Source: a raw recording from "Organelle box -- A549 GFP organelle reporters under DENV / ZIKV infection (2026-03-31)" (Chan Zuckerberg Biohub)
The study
Live A549 human lung adenocarcinoma cells, each well carrying one GFP-tagged organelle marker, were imaged in 3D on a spinning-disk confocal in two uninfected wells, one Dengue-infected and one Zika-infected well per marker. This field is from Dengue well C5. Left: GFP-tagged CLTA, a marker for clathrin-coated vesicles, as a maximum projection that may not span the whole cell depth (gamma 0.7, fixed contrast; brightest parts can saturate). Right: label-free phase, one plane, reconstructed from brightfield. 0.352 µm per pixel. Four frames, at 0, 6, 12 and 18 h after the first; filming began a few hours after virus was added, exact delay and dose not given.

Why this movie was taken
It is one of many fields in a collection made to follow different organelles over time with and without infection; this one was not chosen for what it shows. No channel reports which cells are infected. Cells can move, divide or detach unseen between frames; bleaching, drift and focus are uncorrected. Fields of one well may overlap and are not independent replicates.

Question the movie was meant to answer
In a well given Dengue virus, do the CLTA signal and the cells' number, shape or phase appearance change over 18 h, and does any change differ from that in uninfected wells?

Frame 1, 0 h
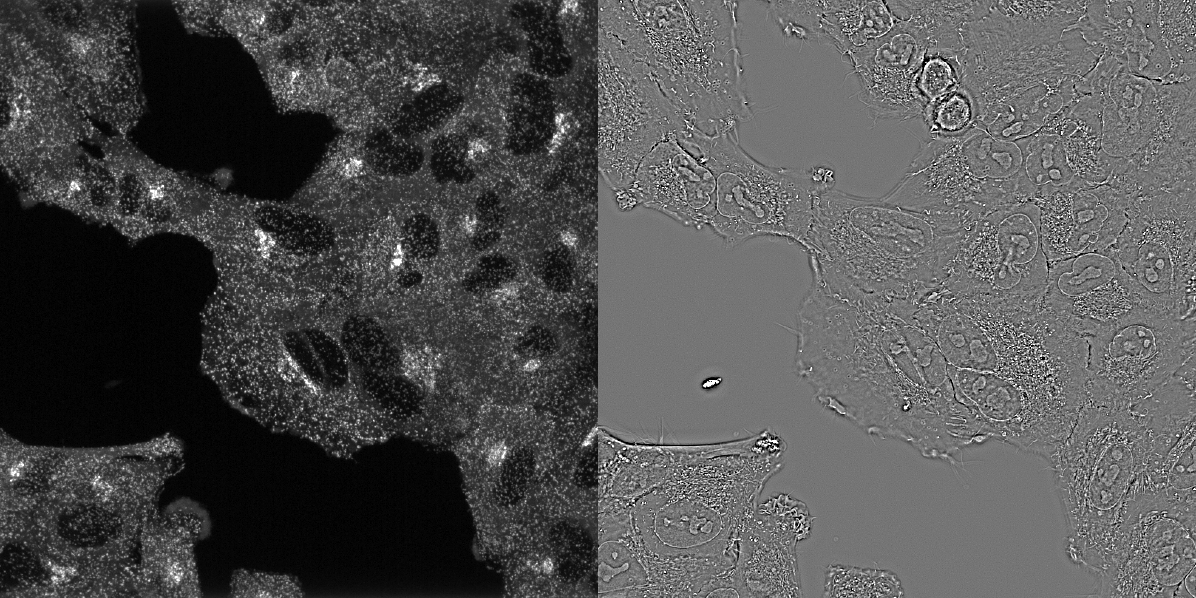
These A549 lung epithelial cells run clathrin traffic at two main sites, and both look intact. Clathrin light chain A (CLTA) joins heavy chains in three-legged triskelia that assemble into coats. At the plasma membrane the coats bend pits into endocytic vesicles; at the trans-Golgi network and endosomes they help sort cargo. Here, CLTA-GFP marks scattered puncta, probably mostly surface pits plus some endosomal coats, and a dense cluster beside many nuclei, as expected for the trans-Golgi/recycling region. The haze between them probably includes unassembled triskelia. Nuclei exclude CLTA; the puncta over them likely sit on membrane above or below, collapsed into the projection.

In other work, dengue virus commonly enters through clathrin-coated pits, replicates on ER membranes and matures through the trans-Golgi, so infection could touch either pool. Filming began hours after virus addition, so much of the first entry may already be past, and nothing here identifies infected cells.

The cells form a spread but incomplete sheet, with broad, thin lamellae facing open space and clear nuclei and nucleoli in phase. Two adjacent rounded cells are probably dividing or newly divided, though loosening cells could look similar. I see no widespread damage; this is the baseline.

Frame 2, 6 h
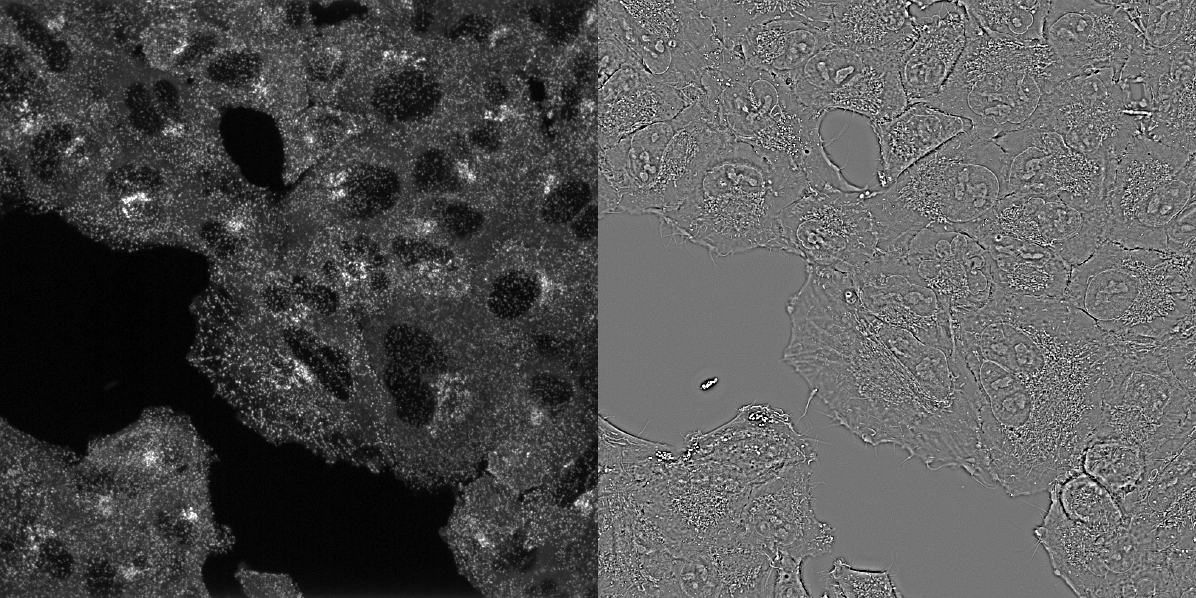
The sheet is still spreading and probably dividing, and its clathrin machinery stays organised. Cells bordering the upper gap have moved in and nearly closed it, leaving a small oval opening, while the lower-left group pushes a ruffled, advancing tip past what remains of its taut, inward-curved edge. Cells now cover about 81% of the field, up from 72%; migration, spreading and added cells could all contribute. The earlier rounded pair is no longer rounded; two compact, flatter cells nearby may be its daughters, which would favour division over loosening. Another adjacent rounded pair at the lower right, each with a visible nucleus, looks like daughters respreading.

CLTA still marks abundant puncta and juxtanuclear clusters. Several clusters look looser and dimmer, but uninfected fields dim by a similar amount, so bleaching, focus or growth could explain it. In the broad cell facing open space, some puncta now form rows where phase shows straight fibres, probably coats arranged along actin bundles or adhesions as the lamella comes under tension. Its neighbour keeps two large, adjacent nuclei beside one CLTA cluster, as at 0 h, so it is probably binucleate. Deeper in the sheet, one nucleus is folded into a rosette around granular cytoplasm.

None of this identifies infection; uninfected A549 cells also spread and divide.

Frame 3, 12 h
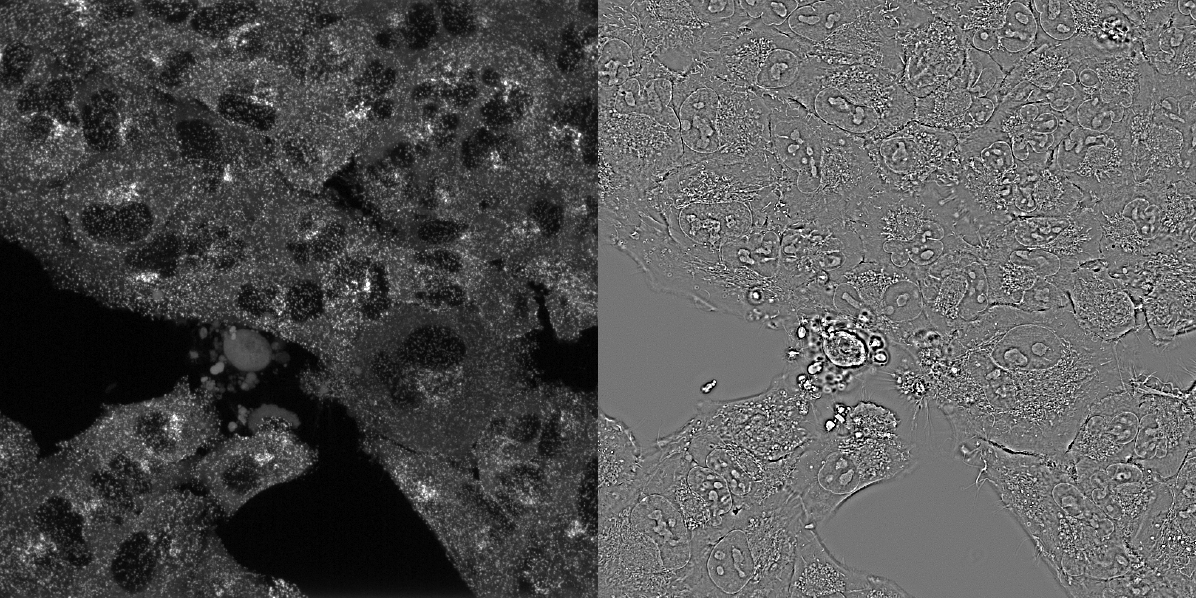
At least one cell at the open edge has died and broken apart, in a manner resembling apoptosis, while most neighbours keep spreading. The remains are a smooth rounded body ringed by small blebs or fragments, bright-edged and granular in phase. CLTA-GFP in them is diffuse, with almost no puncta; coats have probably disassembled as ATP, lipid signalling or protein integrity failed, while membranes still enclose the tagged protein. They lie within the area the broad, fibre-bearing cell covered at 6 h, and about 580 µm² there is newly bare, so that cell is the likeliest casualty, though it could have retracted or moved.

A second smooth CLTA patch nearby is different: it caps a living cell of the lower group as a ruffled bleb, continuous with punctate cytoplasm. Living edge cells carried similar diffuse blebs at 0 h, and uninfected cells do too, so diffuse CLTA alone does not mark death.

Other living cells retain puncta and juxtanuclear clusters. Beside the death site, the cell with two nuclei persists, now visibly dimmer in CLTA than its neighbours. Many nuclei in the crowded upper sheet are lobed or wrapped around granular cytoplasm, more than at 6 h by eye.

The oval opening has closed, small gaps have appeared elsewhere, and the lower group has advanced. The rounded pair is no longer evident, probably respread.

Dengue can kill cells, but isolated deaths also occur in uninfected cultures; one death cannot distinguish the causes.

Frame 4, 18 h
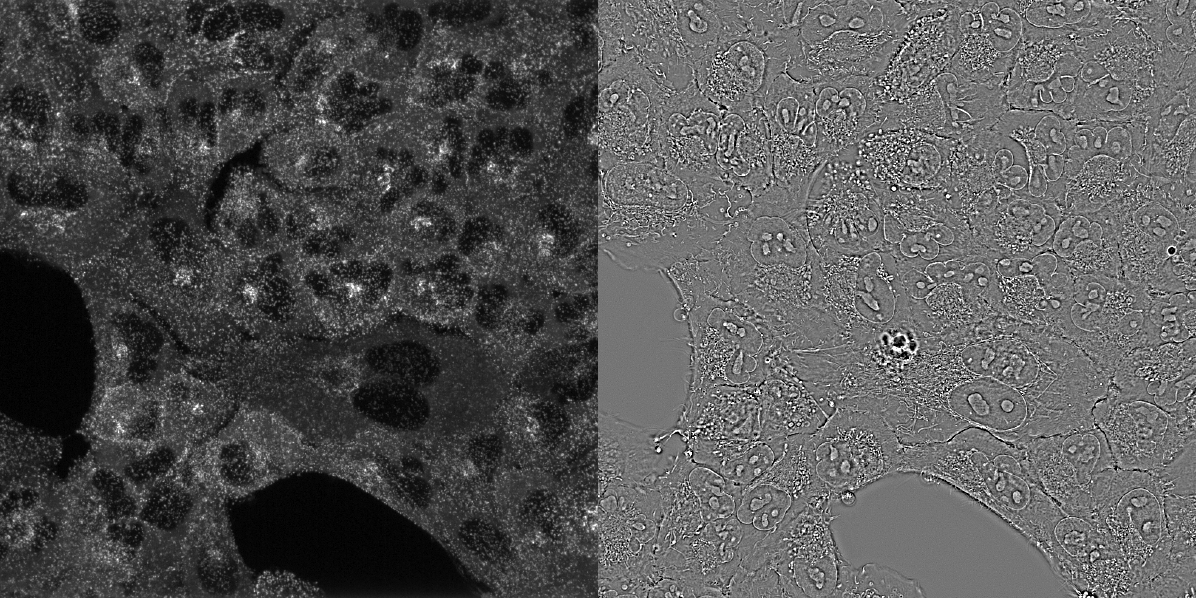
The surviving cells have sealed the site of the death: upper and lower groups now meet across it, dividing most of the open space into two smooth, inward-curved openings. Cells cover about 92% of the field. Much of the bridge is one very broad, flat cell, the dim cell with two adjacent nuclei that sat beside the death site at 12 h. Its granular cytoplasm, fine phase fibres and faint CLTA now stretch across the former gap. The remaining CLTA cluster lies on the bridge side of its nuclei instead of the far side, as if its Golgi and endosomes had turned toward the new spread. Two nuclei have stayed together there since 0 h, so it is probably binucleate, though overlap is not excluded. Thin spreading or falling expression could explain its weak signal; bleaching alone would not single it out. The curved edges suggest contractile actin under tension, though actin is unlabelled.

Most remains have gone. A compact granular cluster persists over the bridge in phase, without matching CLTA-GFP, so it may be debris that leaked or degraded its tagged protein. Neighbours may have engulfed some fragments, but detachment is equally possible.

Elsewhere puncta and juxtanuclear clusters persist, many dimmer. In the crowded sheet many nuclei are lobed or horseshoe-shaped around granular cytoplasm, and a few cells are packed with coarse granules; uninfected fields contain some of both. Death has not spread visibly, and nothing shows whether Dengue contributed.

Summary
These A549 cells keep clathrin cycling between assembled coats and free triskelia while closing gaps in an incomplete sheet. Coats at the plasma membrane take in cargo; coats at the trans-Golgi and endosomes sort it. CLTA-GFP marks probable examples of both, as scattered puncta and juxtanuclear clusters, at 0 h and throughout.

By 6 h cells had narrowed the upper gap to an oval opening, and in a broad edge cell puncta lay in rows near phase-visible fibres. Rounded pairs at 0 and 6 h suggest division, though none was caught in progress. By 12 h the oval had closed, and at least one edge cell, probably that fibre-bearing one, had broken into rounded bodies with diffuse CLTA, resembling apoptosis. By 18 h living cells, including a broad, dim, probably binucleate neighbour, had bridged that site, leaving one granular remnant. Cover rose from about 72% to 92% of the field, through spreading, division, migration or a mix. Many nuclei became lobed as the sheet crowded. CLTA clusters dimmed, but puncta persisted.

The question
Partly. This Dengue-well field changes: cells spread and pack more densely (0 to 18 h), at least one dies (12 h), nuclei look more lobed (6 to 18 h), and juxtanuclear CLTA clusters dim (0 to 18 h). Most of this is not clearly different from four uninfected fields in two wells. Their cover also rose, by 17 to 21 percentage points against 20 here; their brightest 1% of CLTA signal fell 23 to 27% against 22% here; and puncta per cell area stayed nearly level in both. Dimming and closure are therefore no evidence of infection.

Two differences remain tentative. The number of broad, very bright CLTA clusters per cell area fell by about 80% here and in a second field of the same well, against 21 to 51% in uninfected fields, but looser thresholds narrow or remove the gap and these fields are more crowded. Lobed nuclei look commoner in both Dengue fields at 18 h, but uninfected fields have some, and a coarse outline measure did not separate them. No comparable fragmented cell was seen in the uninfected fields, but one of their frames is blank and a single death proves little. With one Dengue well, unmarked infection and six-hour gaps, no change can be assigned to the virus. Several wells matched for density and an infection marker are needed. Lack of visible damage does not show lack of infection.

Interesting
1. Many nuclei at 12 and 18 h, and one rosette at 6 h, are lobed or wrapped around granular cytoplasm, some around a CLTA cluster. Crowding, overlapping cells or failed division could explain this; in other work, flavivirus replication compartments and rearranged cytoskeleton gather beside the nucleus (PMC10754076, PMC10766649), which might press on it. Fairly sure of the shapes, unsure of the cause. Test: DNA, lamin and viral double-stranded RNA staining in 3D, with density-matched controls.

2. A cell with two adjacent nuclei keeps them together at 0, 6, 12 and 18 h while its CLTA dims below its neighbours' and it spreads across the death site. By 18 h its faint CLTA cluster lies on the other side of the nuclei, facing the bridge. It is probably binucleate after earlier failed cytokinesis or fusion; the dimming could be thin spreading or falling expression. Fairly sure it is the same cell, less sure it is one cell. Test: membrane, DNA and Golgi labels, frequent imaging, and endogenous clathrin staining.

3. CLTA puncta form rows at 6 h in a fibre-bearing edge cell. They may be long-lived coats near adhesions; in HeLa cells clathrin plaques carry adhesion proteins and actin but overlapped little with basal stress fibres when N-WASP was depleted (PMC5511353). Moderate confidence in the alignment, low in the mechanism. Test: fast TIRF with actin and paxillin markers, plus transferrin uptake.

